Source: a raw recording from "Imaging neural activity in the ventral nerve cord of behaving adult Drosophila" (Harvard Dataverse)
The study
The authors open the dorsal thorax of adult flies to reach the nerve cord, and use two-photon imaging to record neurons there while the tethered fly moves its legs on a spherical treadmill.

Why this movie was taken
It is one of many trials recording Moonwalker Descending Neurons (split-Gal4 VT44845-DBD; VT50660-AD), whose artificial activation was already known to make flies walk backwards but whose native activity was unknown. Left: x-z cross-section of the neck connective, cutting the axons; vertical is depth, 0.145 µm/px horizontally. Cyan is GCaMP6s (calcium), red is tdTomato (activity-independent), white is both. Cyan rising relative to red reports calcium; shared changes suggest tissue motion, which is uncorrected. Spots are not individually identified and may include other axons. Right: simultaneous infrared side view; yellow is a computed tint marking movement, black means no video (it covers 0.8-245.4 s). 300 frames, 0.821 s apart, 0-245.4 s; each neural image averages two scans. One camera snapshot per frame cannot resolve steps or walking direction. No air puff was detected. There is no control group.

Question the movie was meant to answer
Does calcium in these axons change over the trial, and is any change related to the fly's movements?

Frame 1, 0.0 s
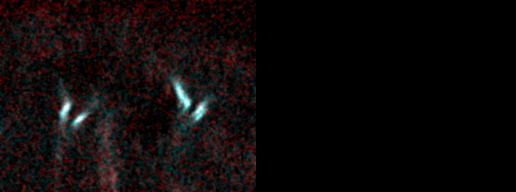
The neck connective is the cable of axons that carries commands from the fly's brain to the leg circuits of the nerve cord, and this section cuts across it. Earlier work describes four moonwalker descending neurons, a pair in each brain lobe (PMC8298091), whose axons run down to the leg neuropils; driving them artificially makes a fly walk backwards. When such an axon fires, voltage-gated channels admit calcium, which GCaMP6s reports with a slow decay that blurs single spikes into bouts of activity. tdTomato fills the same axons whatever their activity, so the trial asks whether GCaMP6s rises relative to it when the fly moves.

Four bright profiles stand out, two on each side of the connective, but they are probably not the four axons. The second member of each pair is displaced from the first in the same direction on both sides, by about 2 to 2.5 µm across the connective, as expected if the tissue moved between the two averaged scans and each side's labelled bundle was caught twice. Each bundle could still hold more than one axon, and identities are unconfirmed. Both proteins are present in every copy. GCaMP6s looks relatively stronger on one side, which could mean higher calcium or simply unequal expression; a single frame gives no baseline to decide. The behaviour video has not started, but such tissue motion hints that the fly is already moving.

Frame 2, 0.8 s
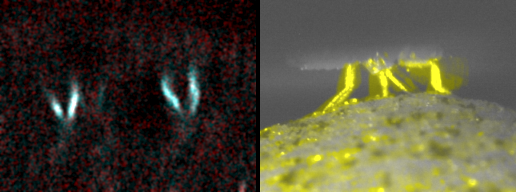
The fly is actively moving its legs as the behaviour video begins: the movement tint marks all visible legs, with fainter areas beside them marking other leg positions, and the ball surface is tinted too, so it is probably turning. Walking is plausible, but direction and gait cannot be read here.

The axons hold roughly the calcium level they had at 0.0 s, with GCaMP6s above tdTomato on both sides, so there is no clear rise with this movement. Their profiles have shifted, tilted and lengthened in both proteins, which points to the connective moving, perhaps pulled by leg or body muscles. One side still looks richer in GCaMP6s, as before; its persistence favours unequal expression, though sustained activity remains possible. With no resting video before it, movement at 0.0 s cannot be excluded, and calcium may already be raised by it.

Each side again appears as two copies, now spread differently, which fits one labelled bundle per side caught at two positions of moving tissue.

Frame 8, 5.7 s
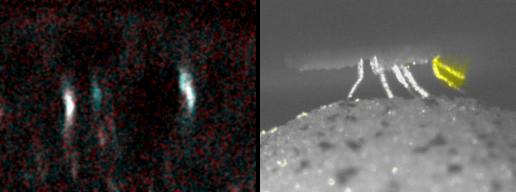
The fly stops walking over this interval, and calcium in the labelled axons probably falls as it does. Its legs change posture and the ball turns through 3.3 s; the ball then slows, and by 5.7 s it is nearly still under planted legs. Only leg movement at one end, off the ball, continues, possibly foreleg grooming.

GCaMP6s slips slowly relative to tdTomato while the fly still walks, and faster once the body quiets, most clearly on one side. By 5.7 s the ratio has dropped by roughly a third on both sides. tdTomato remains strong, so tissue leaving focus alone would not readily explain the change. A fall over a few seconds suits reduced firing followed by calcium clearance and slow GCaMP6s decay. That could link the axons to whole-body movement more than to the remaining leg movement, but the fall begins before the stop, this is one stop, and direction is unknown.

The quieter connective shows one main profile per side, as expected if motion had doubled them before. The lower ratio also suggests calcium was already raised at 0.8 s. A fainter GCaMP6s-rich profile between them persists, unidentified.

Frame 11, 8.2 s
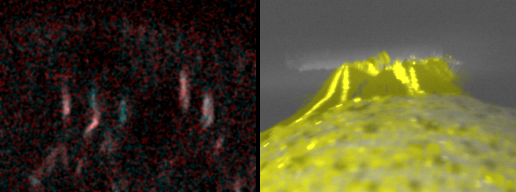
The fly pauses fully, then starts a vigorous whole-body bout, and the labelled axons show no clear calcium rise ahead of it. The last moving leg is almost still by 6.6 s. By 7.4 s the ball turns and several legs shift, and by 8.2 s every visible leg and the ball are moving strongly; walking is likely, its direction unknown.

GCaMP6s keeps falling relative to tdTomato through the pause and into movement onset. At 8.2 s most main profiles are still tdTomato-dominated; one copy on one side looks somewhat richer in GCaMP6s, too little to call a rise. Either these axons did not drive this onset, or GCaMP6s, which takes a fraction of a second to rise, has yet to report their firing. This weakens the link to whole-body movement suggested at 5.7 s.

The connective itself lurches sideways: both main profiles and the GCaMP6s-rich one between them reappear, dimmer, displaced the same way by similar distances. This strongly supports two-scan duplication, not newly active axons.

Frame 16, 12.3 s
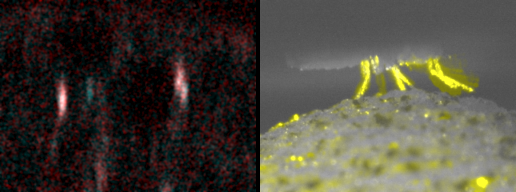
The labelled axons probably fire during this bout rather than starting it. The legs keep changing posture and the ball keeps turning through 10.7 s, then the ball slows. By 12.3 s it is much quieter, with legs gathered beneath the body and one leg at the end reaching off the ball.

GCaMP6s is still low relative to tdTomato at 9.0 s. Its ratio rises on both sides together from 9.8 s and peaks at 10.7 s, about 1.5 to 1.8 times its level at 9.0 s. It then declines, leaving both profiles tdTomato-dominated at 12.3 s. Motion should move both proteins together, so this bilateral ratio change probably reports calcium, and its simultaneity suggests the two sides share a drive.

A lag of over a second after the restart seems too long for sensor delay alone, suggesting that firing began within the bout, perhaps with backward or turning steps that cannot be read here. This partly restores the movement link doubted at 8.2 s, though movement without a clear rise also occurs. The steadier connective again shows one main profile per side.

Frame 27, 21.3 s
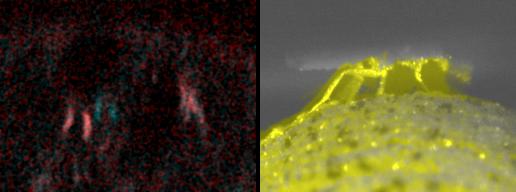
The labelled axons on both sides fire together in a second, stronger calcium event. GCaMP6s has already risen relative to tdTomato by 14.0 s, climbs most steeply over the next frame, and peaks at 14.8 s, at two to three times its 13.1 s ratio, while the fly changes leg posture and the ball turns strongly. tdTomato stays visible, so motion explains the rise poorly.

Calcium then falls as the ball slows. At 15.6 s the ratio is already slipping, and by 17.2 s the ball is still under planted legs. The ratio has lost half its rise about 2.5 s after the peak, and tdTomato dominates both sides by 18.9 s, as expected from calcium clearance and slow sensor decay. One end leg keeps sweeping off the ball for most of this pause, so that action does not sustain the signal. The peak precedes the stop, so the firing belongs to the movement before it.

By 21.3 s vigorous whole-body movement has resumed, yet GCaMP6s remains low, as at 8.2 s. The axons therefore seem not to encode movement vigour; probably they join particular actions within bouts, though sensor delay could hide recent firing. Doubled profiles, including the GCaMP6s-rich one, again indicate tissue motion.

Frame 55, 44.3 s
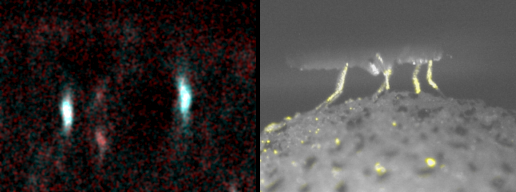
The labelled axons on both sides fire strongly in the seconds before the fly stops, after a weaker and longer event earlier in the same bout. From 21.3 s the fly moves vigorously, with legs changing posture and the ball turning. The GCaMP6s-to-tdTomato ratio stays low until about 24.6 s, then roughly doubles on both sides by 25 to 28 s and wanes unevenly until about 37 s. It looks stronger on one side mainly because that side has a steadily higher ratio, probably through unequal expression. tdTomato again dominates both sides at 36.9 and 40.2 s.

Calcium begins to climb at 41.0 s and peaks on both sides at 43.5 s, at nearly three times its 40.2 s ratio, while the legs and ball are moving and the connective is thrown sideways. By 44.3 s the legs are planted and the ball is nearly still, and the ratio, though still high, has started to fall. The deeper profile between them stays tdTomato-dominated, so the rise is specific to certain axons.

The firing therefore started about three seconds before the stop and belongs to actions within movement, perhaps a backward step; slow sensor decay carries it into stillness. This further weakens the link to whole-body movement proposed at 5.7 s, because the same bout contains vigorous movement with low calcium.

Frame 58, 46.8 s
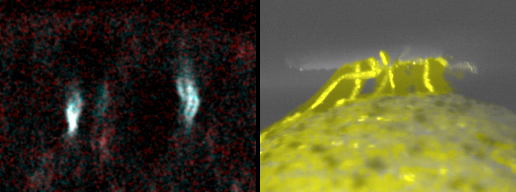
The labelled axons on both sides probably keep firing through the stop and into the next bout, because their calcium barely falls. At 45.1 s the fly is fully still, yet GCaMP6s remains high in both main profiles, only slightly below 44.3 s. In the pause after the 14.8 s event the ratio fell by about a third within two frames. Slow clearance and sensor decay therefore explain this plateau poorly, and some continued firing is more likely.

Movement begins around 46.0 s, with tint beside still-unchanged leg postures. By 46.8 s the legs have changed posture and the ball turns strongly, with direction unreadable. The ratio holds steady or edges up by a few percent on both sides, too little to call a new event. As at 8.2 and 21.3 s, movement onset brings no clear rise, although renewed firing may help to sustain the level. The split strands of both profiles suggest tissue motion.

A faint profile between them looks GCaMP6s-rich once the fly moves, after a weak tdTomato tint during stillness. It may be a different axon, or simply tissue brought into the section.

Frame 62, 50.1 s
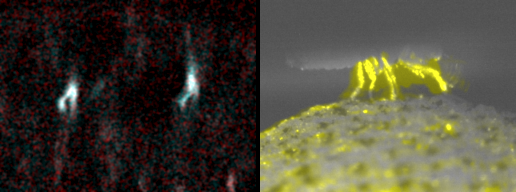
The labelled axons probably keep firing at a moderate level through this bout rather than only clearing calcium from the 43.5 s peak. GCaMP6s stays close to or above tdTomato in the main profile on one side throughout. On the other side it looks weaker at 48.4 s, with tdTomato more evident, then recovers by 50.1 s, a change too small to call a new event. After the 14.8 s peak, by contrast, half the rise was gone within about 2.5 s, so slow sensor decay alone explains this persistence poorly.

The fly moves vigorously until 48.4 s, when both main profiles split into similar pairs, as expected from tissue motion. The ball then slows while the legs gather and reposition, and by 50.1 s one end leg reaches outward. Calcium does not follow this slowing closely.

The faint profile between them looks tdTomato-tinted at 47.6 s despite strong movement, so its tint does not simply follow movement.

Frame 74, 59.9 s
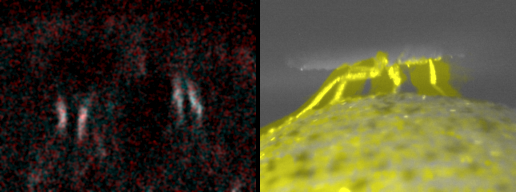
The labelled axons stop firing, or fire much less, while the fly keeps moving. GCaMP6s still exceeds tdTomato in the main profiles on both sides at 51.7 s, eight seconds after the 43.5 s peak, which supports continued firing until then. The ratio then falls on both sides together, halving by 54 to 55 s, and tdTomato dominates both at 56.6 s. This decline resembles the one after 14.8 s and suits calcium clearance with slow sensor decay.

The legs change posture and the ball turns throughout, so stopping cannot explain this fall. General walking is therefore not enough to keep these axons active; a particular action, perhaps backward stepping, remains possible but unreadable.

From 58.3 s GCaMP6s partly recovers on both sides, peaking at 59.1 s about 40 to 70% above its 57.4 s ratio, and remains modest at 59.9 s. One side still looks tdTomato-dominated only because its ratio is lower throughout. This is probably weak bilateral firing, although motion has again split the profiles and small differences are unreliable.

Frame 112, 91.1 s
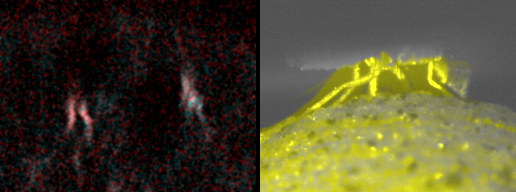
The labelled axons on both sides fire in another event, then stay mostly quiet through a long stretch of vigorous movement. The ball slows briefly around 63.2 s; calcium then climbs as movement resumes and peaks at 64.8 s with legs and ball moving. GCaMP6s outshines tdTomato on one side and only matches it on the other, but both ratios rise by similar proportions, about 40 to 60% over three frames, so the contrast mostly reflects the standing difference between sides. A smaller bilateral event follows at 68 to 69 s, as movement eases a little and one end leg reaches outward.

By 70.6 s this calcium is clearing, and tdTomato dominates both sides from about 71 to 81 s although legs and ball keep moving strongly. A slight bilateral rise at 82.9 s, also during strong movement, interrupts the quiet. This supports a role in particular actions or transitions rather than general walking. At 91.1 s GCaMP6s is slightly up on one side, too little amid tissue motion to call firing.

The profile between them is tdTomato-tinted at 64.8 s but faintly GCaMP6s-rich at several later moments; displaced tissue could explain the change.

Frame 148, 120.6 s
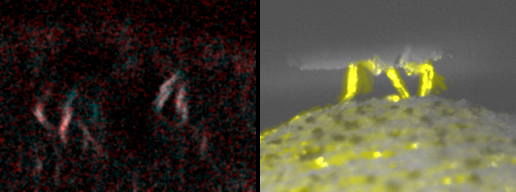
The labelled axons stay mostly quiet on both sides while the fly keeps moving vigorously. From 91 to 114 s the legs keep changing posture and the ball turns in every frame, yet tdTomato dominates both main profiles, with no event comparable to that at 64.8 s. More than twenty seconds of walking without one argues strongly against a signal for general walking or its vigour.

From about 115 s, as the ball slows at times, GCaMP6s creeps up by roughly a third on both sides and stays there to 120.6 s. It approaches tdTomato only in the profile whose ratio is higher throughout. This is far smaller than the events around 43.5 or 64.8 s and at most weak firing.

The profile between them is clearly GCaMP6s-rich at 96.0, 110.8 and 115.7 s. At 96.0 and 115.7 s the main profiles are compact, so motion splitting explains this poorly, and it strengthens the case for a separate axon. It does not brighten with stronger ball movement, so nothing here marks it as movement-related. At 120.6 s its two strands probably reflect renewed tissue motion.

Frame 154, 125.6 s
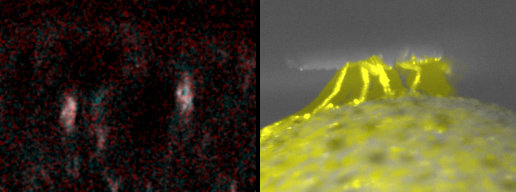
The labelled axons on both sides probably fire briefly as the fly's movement eases, then calcium declines as vigorous movement resumes. At 121.5 s, with the ball turning less and the legs only partly repositioned, the ratio of GCaMP6s to tdTomato jumps by about 60% on both sides within one frame, exceeding balance in the main profile on one side and approaching it on the other. The profiles also become compact, but regained alignment alone should not change the ratio.

From 122.3 s the ball turns strongly and the legs change posture in every frame. GCaMP6s meanwhile slips toward tdTomato, which dominates one side again by 123.1 s, while the other is near balance by 125.6 s after a small, motion-split fluctuation. This modest event places activity near slowing rather than with vigour; the action itself remains unreadable.

Between them, a GCaMP6s-rich part lies above a tdTomato-tinted part in several frames. These may be separate axons, and tissue shifts between them could explain the changing tint.

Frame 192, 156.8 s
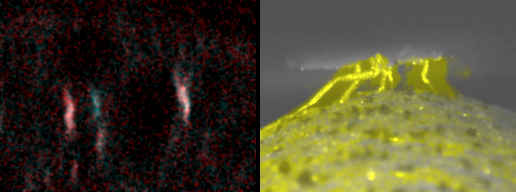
The labelled axons on both sides fire in a series of weak events through another long stretch of vigorous movement. The ratio of GCaMP6s to tdTomato rises at 128.0 s, falls to one of its lowest values at 133.0 s, then rises again at 137.9, 146.1 and 151.0 s before tdTomato dominates both sides at 156.8 s. Each rise occurs on both sides and is far smaller than the event at 43.5 s, and several appear in compact profiles, so motion splitting alone explains them poorly.

The fly's movement differs between them. The ball eases around 137.9 and 146.1 s, when the legs gather beneath the body, but turns strongly at 128.0 and 151.0 s. Slowing is therefore a frequent companion of these events rather than a requirement, and the actions involved cannot be read.

Between the main profiles, the GCaMP6s-rich part lies clearly above a tdTomato-tinted part at 156.8 s, supporting separate axons. It stays GCaMP6s-rich while the main profiles are quiet, through either independent activity or unequal expression, and fades at 146.1 s, when tissue motion also dims the profiles.

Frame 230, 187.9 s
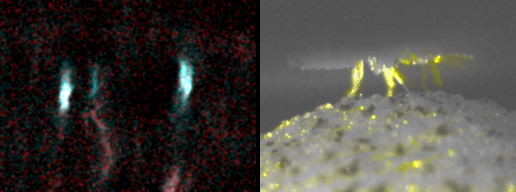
The labelled axons on both sides fire strongly after a long quiet stretch, in an event comparable to the one at 43.5 s. tdTomato dominates both main profiles from 156.8 to 183.0 s while legs and ball keep moving, apart from slight bilateral GCaMP6s gains around 172.4 and 177.3 s, when the ball eases.

The event begins with a stop. At 183.8 s the ball halts under planted legs and the ratio starts to climb; at 184.7 s the fly is almost fully still and the ratio is higher again. At 185.5 s the legs stir, and at 186.4 to 187.1 s they reposition, gathered beneath the body, as the ball turns again. The ratio peaks on both sides at 187.1 s, at almost three times its 183.0 s value, and is just past that peak at 187.9 s, when the ball is nearly still and one end leg reaches off it. Deeper structures stay tdTomato-dominated, so the rise is specific to certain axons.

Here calcium rises before the legs resume, so firing may accompany the halt and the preparation of the next action, possibly a few backward steps, though direction is unreadable. The GCaMP6s-rich part between the main profiles does not brighten comparably, so it probably belongs to a different axon, its tint perhaps reflecting unequal expression.

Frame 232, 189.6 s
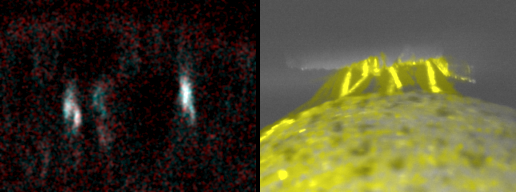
The labelled axons on both sides have probably stopped firing or slowed sharply, and their calcium is clearing. By 188.8 s the ratio of GCaMP6s to tdTomato has dropped by about an eighth on both sides alike, while the supporting legs stay planted, the ball is nearly still and one end leg sweeps off the ball. That leg's movement therefore does not sustain the signal. The decline during this pause, after a rise that began in the pause at 183.8 s, shows that stillness itself does not set the firing.

By 189.6 s every visible leg has changed posture and the ball turns strongly, yet both main profiles have fallen to near balance, with tdTomato slightly stronger in one strand. As at 46.8 s, movement onset brings no visible rise, although sensor delay or the ongoing decay could hide brief firing.

The profile between them splits along with a main profile, as expected from tissue motion, and its upper part stays faintly GCaMP6s-rich while main-axon calcium falls, further supporting a different axon.

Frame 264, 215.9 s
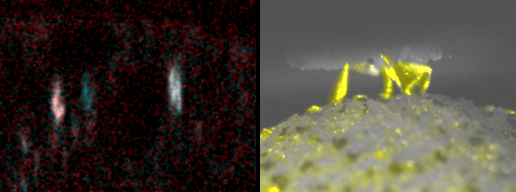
The labelled axons on both sides clear their calcium, then fire strongly twice within six seconds while the fly keeps moving. By 193.7 s tdTomato dominates both main profiles as legs and ball move vigorously, so the fall begun after 187.1 s finishes without help from stillness. GCaMP6s then climbs from 197.8 s and peaks at 200.3 s on both sides, at more than twice its 197.8 s ratio and comparable to the events at 43.5 and 187.1 s. Before this has cleared, a second strong bilateral rise begins after 204.4 s and peaks at 206.0 s.

At both peaks the legs are changing posture and the ball is turning, strongly at 200.3 s and somewhat more slowly around 206 s. Neither event needs a stop, which favours a particular action within movement, perhaps a backward step or a turn; gathered legs near both rises are compatible but not diagnostic.

The signal has mostly fallen by 210.1 s. A weaker bilateral rise at 214 to 215 s precedes the near-stop at 215.9 s, when one side is tdTomato-dominated and the other near balance or slightly above. The profile between them stays faint at the peaks and is GCaMP6s-rich afterward, again suggesting a different axon.

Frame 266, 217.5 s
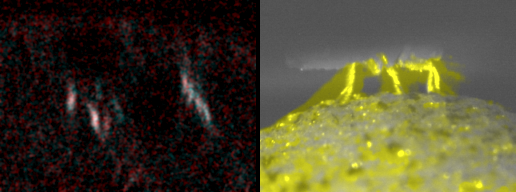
The fly moves from a near-pause into vigorous whole-body movement, and the labelled axons show no clear calcium rise as it starts. At 216.7 s the ball is still almost stationary and only one end leg has clearly extended to a new position. By 217.5 s every visible leg has changed posture and the ball turns strongly, direction unknown.

GCaMP6s nears balance with tdTomato in the tdTomato-dominated main profile at 216.7 s, but slips back by 217.5 s. The other stays near balance, so this is too small and brief to call firing. As at 46.8 and 189.6 s, these axons do not visibly lead the restart, though sensor delay could hide firing that has just begun.

The connective already distorts at 216.7 s, probably pulled by muscles of the body or that leg. Both main profiles and the GCaMP6s-rich one are doubled at 217.5 s. A tdTomato-rich structure below the latter strengthens at 216.7 s, probably brought into the section.

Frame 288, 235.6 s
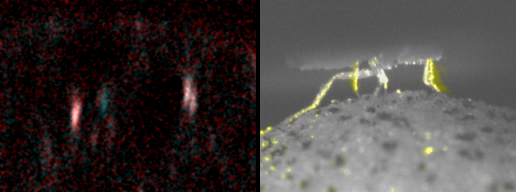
The labelled axons clear their remaining calcium as walking resumes, then stay quiet through another stretch of vigorous movement, and the fly stops without a strong calcium event. The ratio of GCaMP6s to tdTomato halves on both sides between 217.5 and 220.8 s. From 220.8 to 232.3 s the legs keep changing posture and the ball turns, while tdTomato dominates both main profiles, again arguing against a signal for general walking.

By 235.6 s the ball is nearly still under mostly planted legs, with one end leg still moving. The main profiles are compact, yet tdTomato still dominates one side and GCaMP6s only approaches it on the other. Earlier strong events took about three seconds to lose half their rise, so a comparable one at this stop would probably have left more signal, though a weak or early one could be missed. Stopping itself, which coincided with the start of the rise at 183.8 s, therefore seems insufficient; an unseen action around some stops fits better.

The profile between them stays GCaMP6s-rich during this stillness, so it is not tied to movement; unequal expression is favoured, though ongoing activity remains possible.

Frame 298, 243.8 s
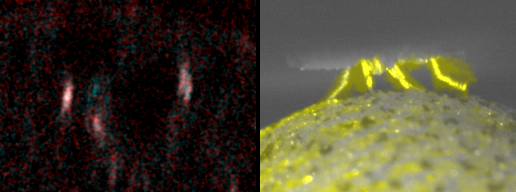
The fly restarts and keeps moving vigorously, and the labelled axons show no strong calcium event. By 237.2 s every visible leg has changed posture and the ball turns; it blurs most at 241.3 s and may ease by 243.8 s. GCaMP6s approaches tdTomato on one side from 237.2 to 238.0 s, in motion-split profiles, and on the other from 239.7 to 242.1 s, when that profile is compact. tdTomato again has the edge on both sides by 243.8 s. At most this is weak, unsynchronised firing, unlike the strong bilateral events at 43.5, 187.1, 200.3 and 206.0 s.

Over the trial so far, calcium in these axons does change, but in events that movement or its vigour alone does not predict. They probably join particular actions, sometimes near slowing; backward stepping remains untested here.

Between the main profiles, the GCaMP6s-rich part again lies above a tdTomato-rich part, now brighter, probably through tissue motion. Their different ratios further support separate axons with unequal expression.

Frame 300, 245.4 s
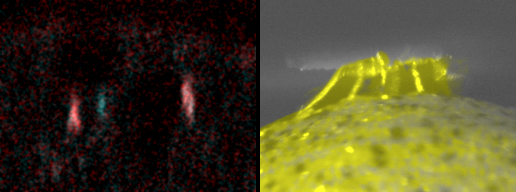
The labelled axons on both sides stay quiet as the trial ends, although the fly is still moving vigorously. Every visible leg changes posture between frames and the ball keeps turning, most strongly at 245.4 s. GCaMP6s nonetheless slips further below tdTomato in both main profiles. They are motion-split at 244.6 s but compact again by 245.4 s, so the low ratio is not just blurring. Any weak firing suspected around 240 s has therefore probably ended, and vigorous movement again fails to recruit these axons. This supports discrete events tied to particular actions, which this video cannot identify; with one fly and no control, the link remains a correlation.

Between them, the tdTomato-rich part fades by 244.6 s while the GCaMP6s-rich part persists. Tissue motion probably carried the former out of the section, which supports separate axons. The latter's steady GCaMP6s excess suits unequal expression, though sustained activity cannot be excluded.

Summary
The neck connective carries commands from the brain to the leg circuits. Each side shows one main labelled profile, which may hold several axons; the four seen at 0.0 s were probably two doubled by tissue motion. Firing admits calcium, which GCaMP6s reports with a slow decay, while tdTomato, steady over the trial, gives an activity-independent reference.

GCaMP6s was probably already raised at 0.0 s and fell as the fly stopped by 5.7 s. Strong bilateral events peaked at 14.8, 43.5, 187.1, 200.3 and 206.0 s, each raising its ratio to about three times the quiet level. Weaker bilateral events came at 10.7, 25 to 37, 59.1, 64.8, 68 to 69, 121.5, 128.0, 137.9, 146.1 and 215.0 s. After single events half the rise was usually lost within about 1.6 to 3.3 s, but after 43.5 s calcium stayed high until 51.7 s, probably through continued firing.

Between events tdTomato dominated through long vigorous movement, as at 71-81, 91-114, 157-171 and 220.8-232.3 s.

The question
The movie answers this partly. Calcium very probably changes: GCaMP6s far outshines tdTomato at the strong peaks but falls below it at 21.3, 56.6 and 245.4 s, including in compact profiles, which motion explains poorly.

The link to movement is only partial. The ball was turning at every strong peak, yet the ratio is weakly and inversely related to how much it turned (correlation about -0.3). Restarts bring no clear rise (46.8, 189.6, 217.5 s); one stop accompanied the start of an event (183.8 s), while another brought no strong one (235.6 s). Activity probably accompanies particular actions, some near slowing and some in full movement (128.0, 200.3 s). Whether these are backward steps cannot be read, and one fly and no control leave a correlation.

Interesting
1. The two sides rise and fall together (correlation 0.95 for the main profiles), and a second trial of this fly shows the same. One side's higher ratio is fairly constant, so it suggests unequal expression more than one-sided firing. Moonwalker neurons are electrically coupled through gap junctions between their cell bodies and fire synchronously (PMC13001486, a preprint), which could explain this, as could shared brain input. Breaking the coupling while imaging both sides would test it.

2. A GCaMP6s-rich profile between the main ones appears through quiet periods (21.3, 245.4 s), follows neither main-axon calcium nor movement, and does not brighten comparably at 187.1 s. It is probably a different axon with unequal expression, though sustained activity is possible. Tracing single labelled cells and imaging under anaesthesia or silencing would separate these.

3. At 183.8 s calcium began to rise as the fly halted and kept climbing before the legs moved again, whereas the other strong events rose within movement. These axons might help switch between actions, for example stopping before reversing. In other tethered flies spontaneous backward walking is scarce and brief (PMC9605690), which would suit rare events. I am unsure: sensor decay and unread steps could contribute. High-speed video with ball rotation in three axes, then silencing the axons during spontaneous stops and reversals, would test it.

